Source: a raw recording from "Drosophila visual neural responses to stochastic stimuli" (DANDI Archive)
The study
The authors altered ion channel expression in single cell types of the fly motion-detection circuit, to ask how the timing of excitatory and inhibitory inputs affects the speed tuning of the direction-selective T4 (light edges) and T5 (dark edges) cells. T4 receives excitation from Mi1 and Tm3 and inhibition from Mi4 and CT1.

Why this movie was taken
It is one of many recordings across manipulations and controls, not chosen for what it shows, and may be uneventful. A living female Drosophila carries RNAi against the calcium channel cacophony in Mi4; T4 and T5 in the optic lobe express GCaMP6f (brighter when calcium rises), imaged by two-photon at 930 nm. Left: fluorescence. Right: dF/F against each pixel's 25th percentile in the clip, black -92.5%, white +583.6%. The clip covers 0 to 59.69 s in 195 frames, each averaging 4 raw frames (about 0.31 s at the stated 13 Hz; the series header says 3 Hz, taken to be an error). It is the start of a longer recording. Visual stimuli were used, but their identity and timing here are not stored. Frames appear already motion-corrected; 52 raw frames were moved back, so black margins and jumps can occur. Horizontal stripes or uniform flicker are probably stray stimulus light. Scale and orientation are unknown.

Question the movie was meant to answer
Does calcium in T4 and T5 change during the session, and where and when, in a fly with this Mi4 manipulation?

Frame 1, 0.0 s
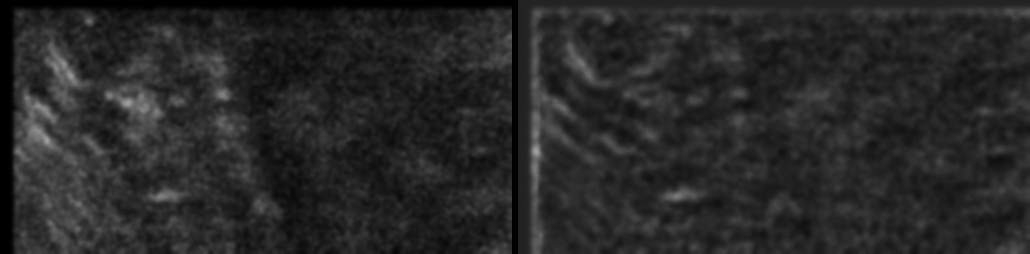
T4 and T5 cells are the fly's first direction-selective motion detectors. T4 dendrites, in the innermost medulla layer, compare fast excitation from Mi1 and Tm3 with spatially offset inhibition from Mi4 and CT1. T5 does the equivalent for dark edges in the lobula. Both send axons to the lobula plate, where terminals are sorted into four layers by preferred direction. Mi4 is known from other work to be GABAergic, and cacophony is the main presynaptic calcium channel, so its knockdown should weaken Mi4 release and alter the inhibition that shapes T4 speed tuning. T5 receives no major Mi4 input and should be less directly affected.

At the start, most GCaMP6f-expressing neurites appear to hold low calcium: much of the neuropil is dim and near its baseline in dF/F. Parallel strands at one edge are probably bundled T4/T5 neurites, and the patches beside them probably terminals or dendrites, though the layers cannot be assigned. One short, elongated neurite profile is bright in both panels, so it may be active. The strands are also raised in dF/F, but such thin, sharp structures would look the same if the tissue sat slightly displaced from its usual position. A single frame cannot show a visual response.

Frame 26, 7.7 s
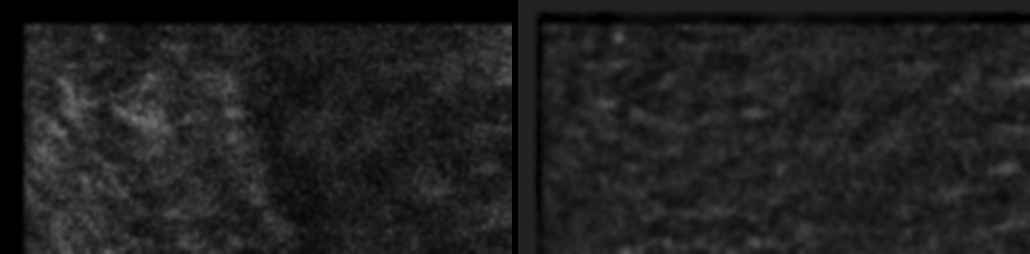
Calcium in one T4/T5 strand rises and clears within the first two seconds, and the neurites then stay quiet. The strand is brightest at 0.3 to 0.6 s, together with a process it leads into. It fades in place to about a third of its peak by 1.2 s and to baseline by about 1.8 s, a pace GCaMP6f decay allows. A faint glow across the whole field, probably stray stimulus light, fades over the same second, so this may be the end of a response to an earlier change on the screen. The short profile that was bright at the start has nearly gone by 0.3 s, so it may have been a neurite that only appeared bright because the first frame sat out of place.

From about 2 to 7.7 s dF/F is nearly flat. Faint streaks, as at 6.5 and 7.7 s, appear when the stored frames are misaligned, so they are not good evidence of firing. Weakened Mi4 release has thus not produced obvious ongoing T4 activity here, although relative dF/F would hide a steadily raised baseline.

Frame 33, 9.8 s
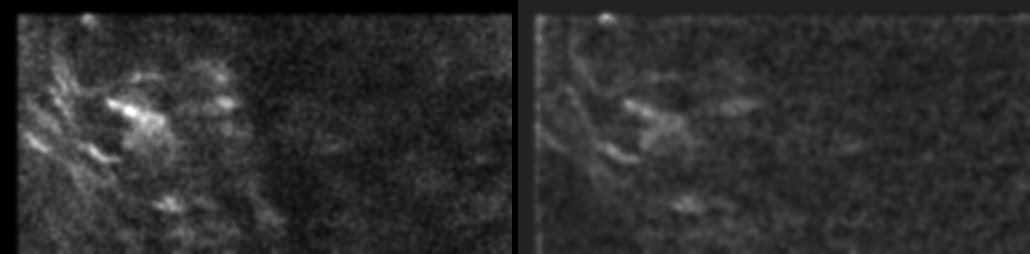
Calcium now rises in several T4/T5 neurites one after another, the first sustained activity of the clip, and it starts as light from the screen probably begins to increase. One strand in the bundle brightens from about 8.3 s, a hooked neurite at its inner end joins at 8.9 s, and a short profile deeper in the neuropil at 9.2 s. By 9.5 s a short inner neurite is the brightest, and the patch it adjoins follows by 9.8 s with a few spots on the border.

A signal travelling down one axon would take milliseconds, so this order suggests different cells being recruited in turn, as when an edge crosses the receptive fields of retinotopic T4/T5 cells. From about 8.3 s a uniform glow also grows by a similar amount over dim and bright structures, as stray light from a brightening screen would. T4, which responds to brightening, is therefore the likelier source, though T5 carries the same sensor. The neurites hold their places from 8.3 s on, which argues against drift. An effect of the Mi4 knockdown cannot be judged from this alone.

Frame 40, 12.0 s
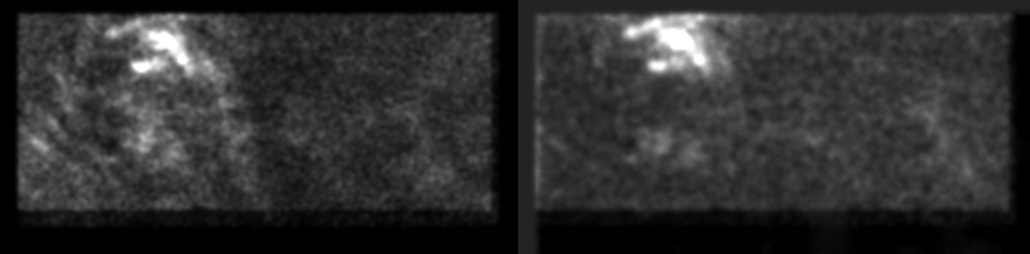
Calcium surges in a second group of T4/T5 neurites as the first group quiets and the stray light nears its maximum. The short inner neurite and its adjoining patch stay raised until about 10.5 s, then fade by 11.1 s, compatible with GCaMP6f decay. A neighbouring patch brightens modestly from 11.1 to 11.7 s.

A branched cluster at the near end of the neuropil, only faintly raised at 11.7 s, becomes the brightest structure so far by 12.0 s. Branched processes brightening together would fit one cell's arbor or a few neighbouring cells driven at once, perhaps by a bright edge reaching their receptive fields. The stored frames jump here, but once realigned the quiet strands and lower border keep their usual place and sharpness, so tissue movement or a general focus change explains the surge poorly. Beyond the border a faint patch also rises from 11.4 s and shifts along that neuropil by 12.0 s, probably a weak response there.

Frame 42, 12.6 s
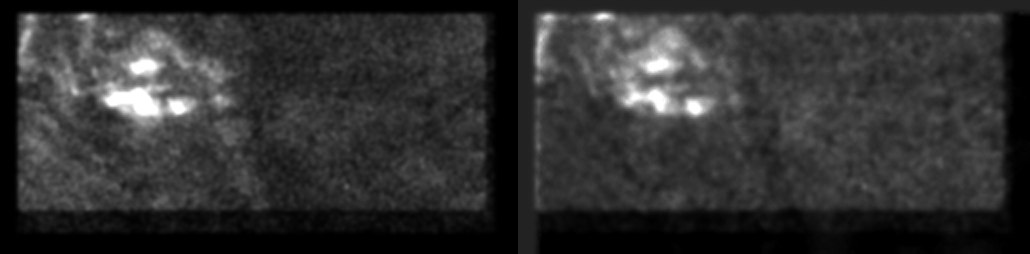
Calcium is passing from one group of T4/T5 neurites to the next along the neuropil. The branched cluster is still bright at 12.3 s, when the short profile beside it swells and a row of separate profiles appears between the cluster and the earlier modest patch. By 12.6 s the cluster has mostly faded and this row has strengthened, while the modest patch is already gone. Neighbouring retinotopic cells driven in turn by a moving edge would produce this order.

The short profile and the row each hold their place while their brightness changes in different directions, and the quiet strands and lower border keep their position and sharpness, so the handover is probably real activity rather than movement or refocusing. The cluster's loss within about 0.3 s is quick for GCaMP6f, so a small local depth change may still add to it. The neuropil beyond the border shows little change, so the drive is local rather than general excitation from weakened Mi4 inhibition.

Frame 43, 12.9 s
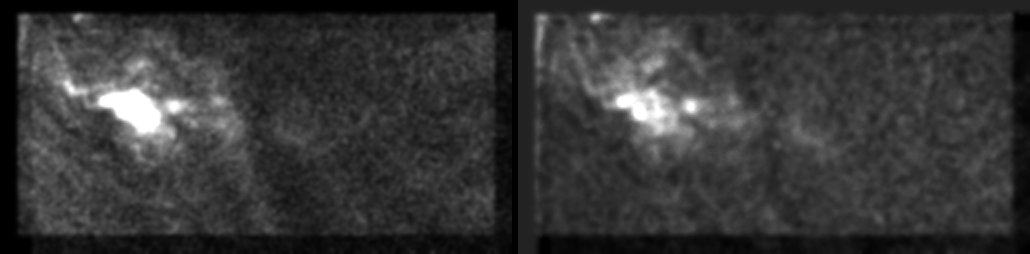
Calcium stays high in the T4/T5 neurites of the row as the active zone moves a further step along the neuropil. The row's inner profiles now form part of a larger bright patch, and a strand leading into it brightens, as incoming axons would if they belonged to the same active cells. The profile at the far end of the row, toward the border, persists but shrinks, and the short profile at the near end, bright at 12.6 s, falls to faint within about 0.3 s.

The patch is so bright that its raw signal saturates, so its apparent uniformity there says little. The dF/F, strongest in its inner part, is the better guide to where calcium is highest. Once realigned, the border and strands lie where they did before, and the peak continues in the direction it has taken since 12.0 s. Both favour neighbouring cells driven in turn over sideways movement, although a slight depth change cannot be excluded. A faint streak beyond the border is too weak to call a response alone.

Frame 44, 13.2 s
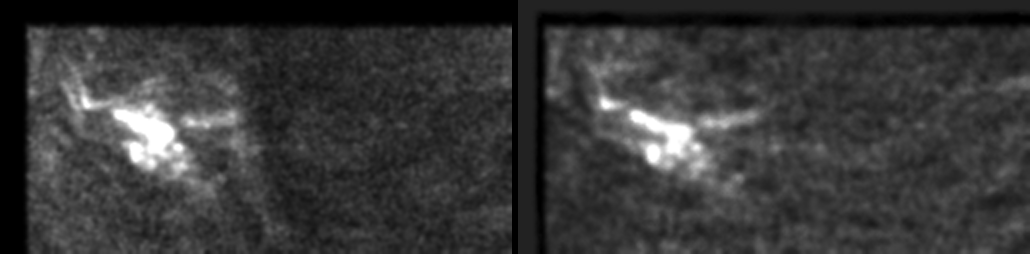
Calcium stays high in the patch of T4/T5 neurites, now resolved as a branched, beaded arbor, and the rise has spread a little farther along the neuropil. The strong dF/F, confined to the inner part at 12.9 s, now fills a thick process and several round swellings beside it. Swellings like these would fit presynaptic varicosities or dendritic knots, but the frames cannot say which. A kinked strand runs up to the process, and a thin branch reaches from its other side toward the neuropil border, so these may belong to one cell or a few touching ones.

That branch lies where the separate round profile was. Calcium filling more of one neurite, or a slightly different plane through it, could each turn a dot into a line within 0.3 s. The jump between stored frames is no sign of either, because the tissue moves exactly as far as the frame was shifted. Some profiles of the earlier row may therefore be parts of connected neurites. The neuropil beyond the border remains near baseline, so there is still no general T4/T5 excitation.

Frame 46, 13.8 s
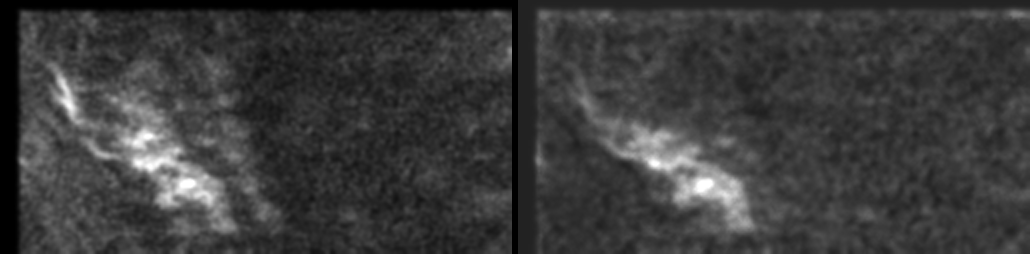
Calcium stays raised in this group of T4/T5 neurites, but its peak now lies farther along the neuropil. By 13.5 s the thick process has broken up into weaker patches and the branch toward the border is only a trace. Between 13.5 and 13.8 s the near part of the patch dims while a compact profile at its far end becomes the brightest point and the surrounding neurites rise. The tissue stays in place across both steps, so neighbouring cells or branches driven in turn explain this better than sideways movement, though a small depth change could add to it.

The strand now runs continuously into the patch, like an axon or dendritic trunk joining its arbor. Its signal nearly triples over rest by 13.8 s, so it is probably active with the arbor it feeds rather than merely showing resting GCaMP6f. The parallel band along the border changes little, so the rise remains local to this row.

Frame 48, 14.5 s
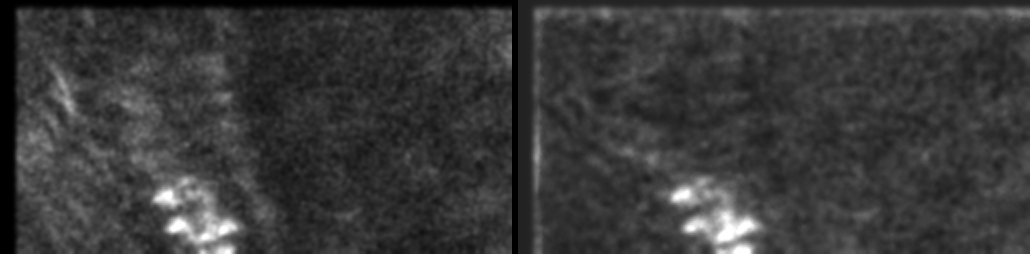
Calcium now rises strongly in T4/T5 processes at the far end of the neuropil while the part nearer the strand goes quiet. By 14.2 s several compact profiles brighten steeply in both panels, including new ones at the edge of the field, so the activity may continue beyond it. By 14.5 s they remain bright, whereas the near part has faded over two successive frames to almost baseline, a pace GCaMP6f decay allows.

Since 12.0 s the active zone has crossed about two thirds of this row at a fairly steady rate, in about 2.5 s. Neighbouring retinotopic cells answering an edge that crosses their receptive fields would do this, and tissue movement would not, because the border and strand keep their places. The knots could be axon terminals or dendritic clusters of individual columns.

The strand dims in step and has almost vanished in dF/F by 14.5 s, so its cells are probably returning to rest. The neuropil beyond the border stays near baseline.

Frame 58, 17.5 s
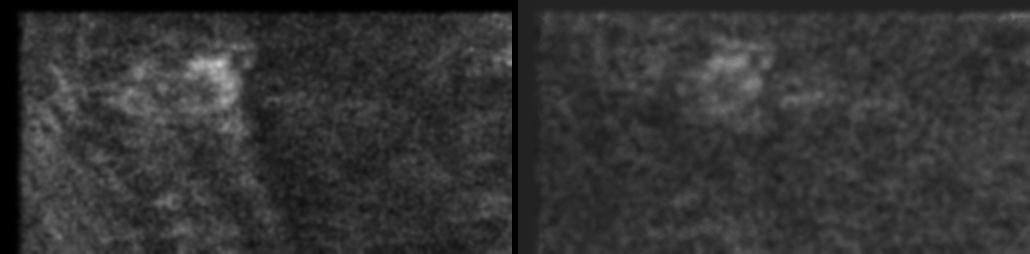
Calcium in the far T4/T5 processes falls back toward rest after the sweep, as expected of real activity. The bright knots lose much of their signal by 15.1 s, more by 15.4 s, and leave only weak traces from 16.0 s. They fade together and keep their arrangement, while the strand and neuropil border stay recognisable. That fits calcium being cleared by pumps and buffers, with GCaMP6f following over several hundred milliseconds, better than knots slipping out of focus. The stray light now holds a steady high level, so the drive, probably an edge, has apparently ended or moved beyond the field. Nothing suggests that weakened Mi4 release keeps these cells active.

At 17.5 s a ring-like patch against the border, at the opposite end, brightens. The tissue shifts slightly sideways just before this, but the shift is largest at 17.2 s, when the patch is still dim, and is already easing when the patch is brightest. A brief local calcium rise is therefore more likely than simple displacement, though depth could still change.

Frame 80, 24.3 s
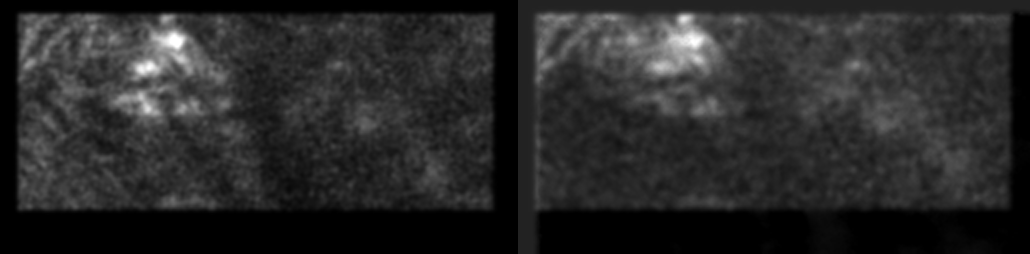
The ring of T4/T5 neurites against the border produces repeated brief calcium rises, and then a larger event begins at the near end of the neuropil. The ring rises at about 19.7 to 20.0 s, 21.5 s and 23.1 s, returning near rest between, as it did after 17.5 s. A small sideways shift of the tissue comes about 0.3 s before each peak. The ring is dim at first and bright a frame later at almost the same offset, so displacement alone does not explain it. Movement by the fly, or of its eye, might drive these cells through self-made image motion. A profile near the field's edge beyond the border also brightens, most at 23.1 to 23.4 s. The return to rest between rises argues against constant excitation from weakened Mi4 release.

The stray light begins to fall from about 21.5 s. By 24.0 to 24.3 s bright knots appear where the 12.0 s sweep began, while a band beyond the border brightens and moves along that neuropil. The quiet strands and lower border keep their sharpness, so this is probably activity, and dimming makes T5 the likelier responder.

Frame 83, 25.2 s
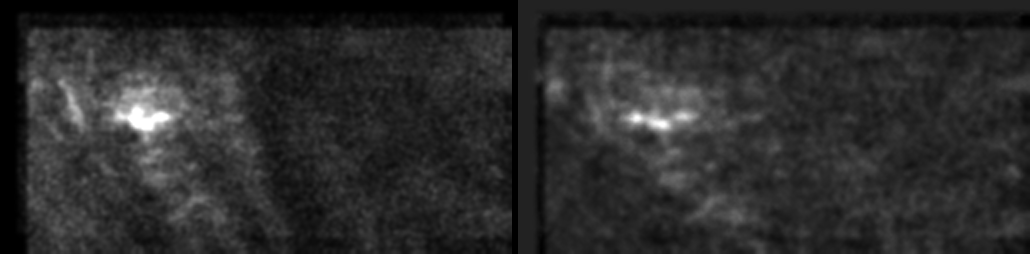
The calcium rise moves along the T4/T5 row and by 25.2 s is concentrated in one small set of processes. At 24.6 s many profiles are moderately raised across the patch, and by 24.9 s most have weakened. A chain of about three adjoining swellings then becomes by far the brightest structure in both panels. The swellings could be varicosities on one neurite or the terminals or dendrites of neighbouring cells. GCaMP6f can rise within 0.3 s. The frames jump in this step only because of the correction applied to them, so sideways movement is not the cause, though a bright neurite entering the plane remains possible.

The faint band beyond the border travels along its neuropil in the same sense at 24.3 to 24.6 s and is almost gone by 24.9 s, so it is probably a parallel T4/T5 response to the same drive. A strand appearing beside the patch brightens at 24.6 to 24.9 s, and another doubles in brightness by 25.2 s, so these may be axons of the active cells. Weaker profiles farther along are also raised at 25.2 s.

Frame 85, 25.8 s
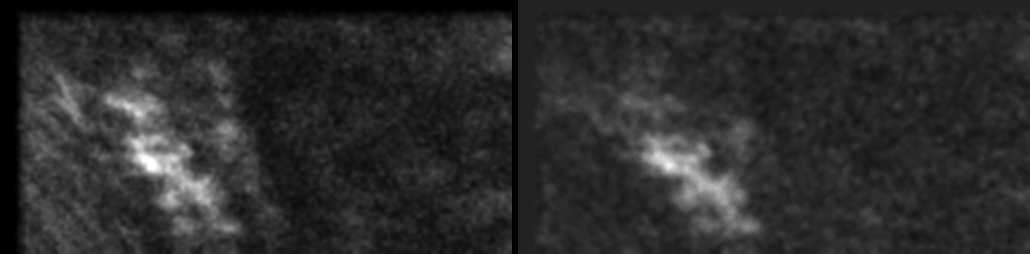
Calcium now rises farther along the T4/T5 neuropil as it falls nearer the strand, so the weaker profiles seen at 25.2 s respond in turn. At 25.5 s the chain of swellings is still bright when a curved process and a round profile beyond it brighten sharply, with weaker rises farther on. By 25.8 s these lie within a broad, continuous raised band, while the chain keeps moderate raw fluorescence but little dF/F.

The same row is recruited in the same order as at 12.0 to 14.5 s, at a similar pace, as if neighbouring retinotopic cells were crossed again by an edge moving the same way. This time the stray light is falling rather than rising. T4 and T5 tuned to one direction project to the same lobula plate layer (PMC7069908), so a shared row answering both a bright and a dark edge would fit T4 first and T5 now. The strand and border hold their places once realigned, so movement does not produce the order. The neuropil beyond the border is back near baseline.

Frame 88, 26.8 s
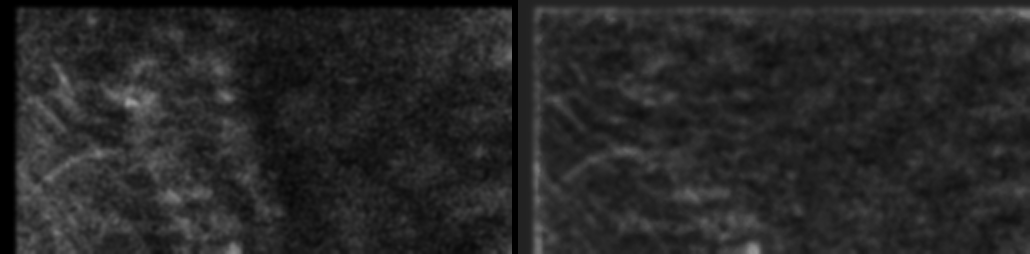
Calcium in this group of T4/T5 processes falls back toward rest, and the part nearest the strand recovers first. By 26.2 s the broad band has resolved into three strongly raised clusters stepping along the neuropil. They hold their places as they dim: the near cluster is much weaker by 26.5 s while the farther two remain clearly raised. By 26.8 s only traces are left, except for a knob at the edge of the field that stays bright.

This orderly loss over about 0.6 s suits GCaMP6f decay, and the stable positions strengthen the case that neighbouring cells or branches were driven in turn. The regular spacing could reflect successive columns, but that is a guess.

A curved neurite joining the near cluster appears in both panels at 26.2 s and stays visible after that cluster fades. It may be an axon clearing calcium more slowly, or a resting neurite newly in the plane. A faint spot beyond the border at 26.2 s does not last. Weakened Mi4 release again leaves no sustained activity in these clusters.

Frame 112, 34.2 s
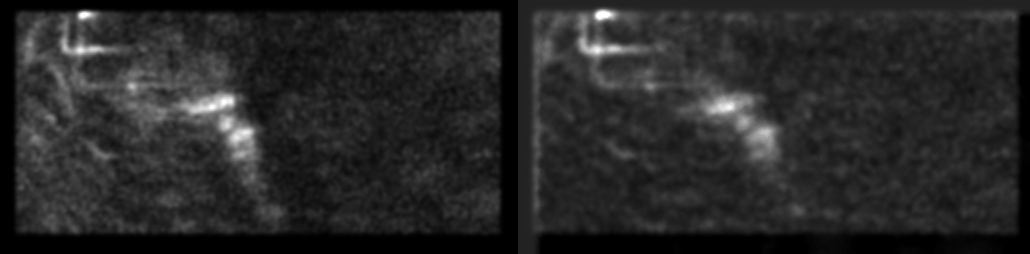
After about four quiet seconds, with the stray light low, a new calcium wave runs along a different row of T4/T5 neurites and in the opposite direction. The quiet spell to about 32 s is further evidence against weakened Mi4 release keeping these cells active. As the light starts to rise again, strands at one edge brighten by 32.6 s. At 32.9 s the row on the border lights up at its far end, beside a few clusters of the inner row. The border signal then advances through 33.2, 33.5 and 33.8 s to the middle of the border at 34.2 s, fading behind itself.

The inner row, which led both earlier sweeps, is now only weakly raised. Rows that prefer opposite sweeps would fit adjacent lobula plate layers, which represent opposite motion directions (PMC7069908), with the rising light favouring T4. The border holds its course once realigned, so tissue movement does not explain the wave. A sharply angled neurite near the strands brightens from 33.5 s and lasts several frames, so it may be an active axon rather than a distortion.

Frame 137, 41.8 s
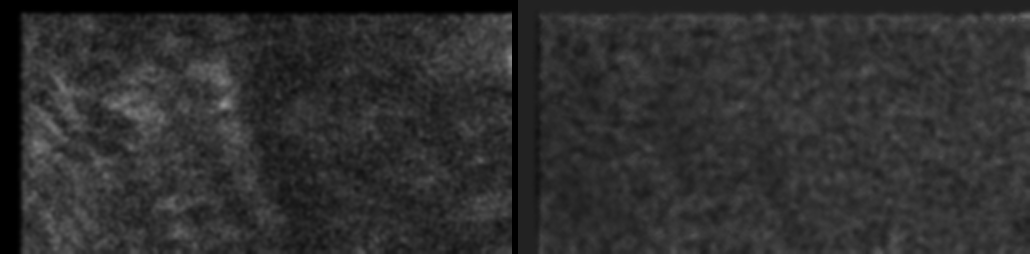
The border wave of T4/T5 calcium first completes its course: the near end of the border is brightest at 34.5 to 34.8 s and has faded by 35.7 s. Cells along the whole visible border have thus been recruited in turn in about two seconds, and each recovers soon after.

A second, weaker group follows while the stray light is still rising. Strands and the hooked neurites at their inner end brighten from 36.3 s, and a short profile deeper in the neuropil peaks near 37.2 s with a few neighbours. They keep their places over several frames and fade by about 38.5 s, so this is probably real activity despite some misalignment streaks. The ring-like group against the border then rises briefly at 39.1 s and more weakly at 40.6 s. As before, each rise comes just after a small sideways shift of the tissue.

By 41.8 s the patches still visible in raw fluorescence are flat in dF/F, so they mostly show resting GCaMP6f under the steady light. Weakened Mi4 release still produces no obvious sustained activity.

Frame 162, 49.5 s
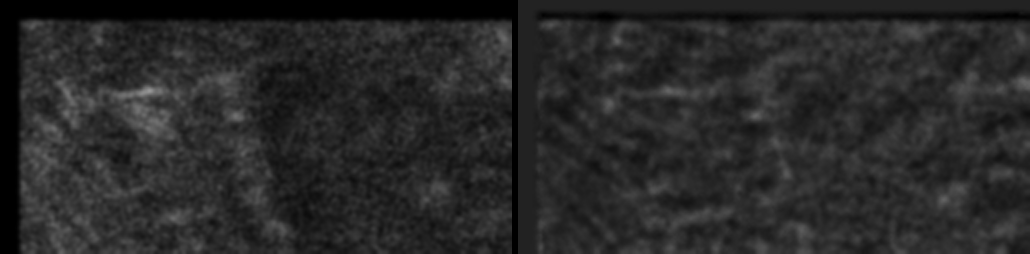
After a quieter spell through 44.3 s, a second strong calcium wave runs along the border row of T4/T5 neurites, again from its far end. It enters at the edge of the field at 44.9 to 45.2 s, forms a chain of very bright swellings at 45.8 to 46.2 s, and reaches the near end of the border by 47.4 s, fading behind itself. A curved neurite and a small process inside the neuropil brighten with the chain at 45.5 to 45.8 s. At 47.1 s a long process from the strand side lights up where the wave has arrived, as an axon or dendrite active with its arbor would.

The stray light, steady until now, falls by the end of the interval, so a dark edge moving the same way as the last border wave, and T5, are likely. The inner row again responds weakly. The stored frames move, but the swellings keep their order along the border. Beyond the border a patch rises at 46.8 to 47.4 s and other profiles, nearer the other end, at 48.0 to 48.3 s, moving in the same sense. By 49.5 s only weak signal remains. Weakened Mi4 release leaves these events brief and local.

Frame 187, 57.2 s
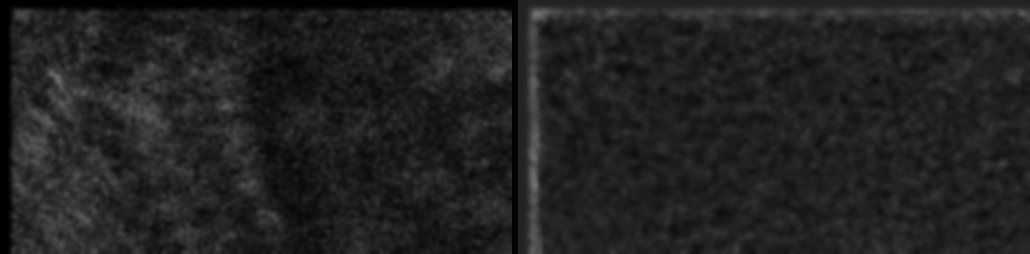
Calcium in the T4/T5 neurites returns to rest as the stray light falls back to its low level, and stays low for about six seconds. The patch beside the strands keeps a weak local rise around 49.8 to 50.5 s, about a third as strong as its first rise near 10 s, and this has faded by about 51 s. The long process is gone by 50.8 s, and the patch beyond the border keeps only a trace then. All are compatible with brief activity ending and GCaMP6f decaying.

The strands and the patch they meet remain visible in raw fluorescence throughout while their dF/F is flat, so they mostly show resting GCaMP6f. A short raised profile beside the strands at 52.0 s lies against the bright rim that motion correction leaves at the edge of the field, so it is not good evidence of activity.

The cells therefore keep alternating between brief local events and quiet spells, and the long quiet spells come while the light is steady and low. Weakened Mi4 release does not visibly hold them active.

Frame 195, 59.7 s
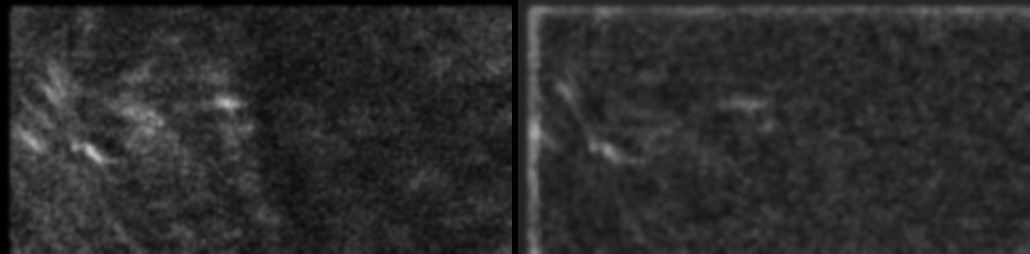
Calcium rises again in a few T4/T5 neurites after the long quiet spell, just as the stray light starts to increase. The strands brighten from 57.8 s. The hooked process at their inner end strengthens from 58.5 to 59.4 s in both panels, keeping its place and form, then eases slightly by 59.7 s. A build-up over about a second suits calcium accumulating during sustained or repeated drive. A process on the border is bright by 59.4 s and more clearly raised in dF/F by 59.7 s, so another cell or branch is joining.

These are the same neurites, recruited in much the same order, as at about 8.6 to 9.8 s, some 50 s earlier, when the light also began to rise. A visual sequence that starts again would explain this, and refocusing would not readily bring the same set back in order with the light. The neuropil beyond the border stays flat. The clip ends before these signals decay, so their duration, and any effect of weakened Mi4 release on it, cannot be judged.

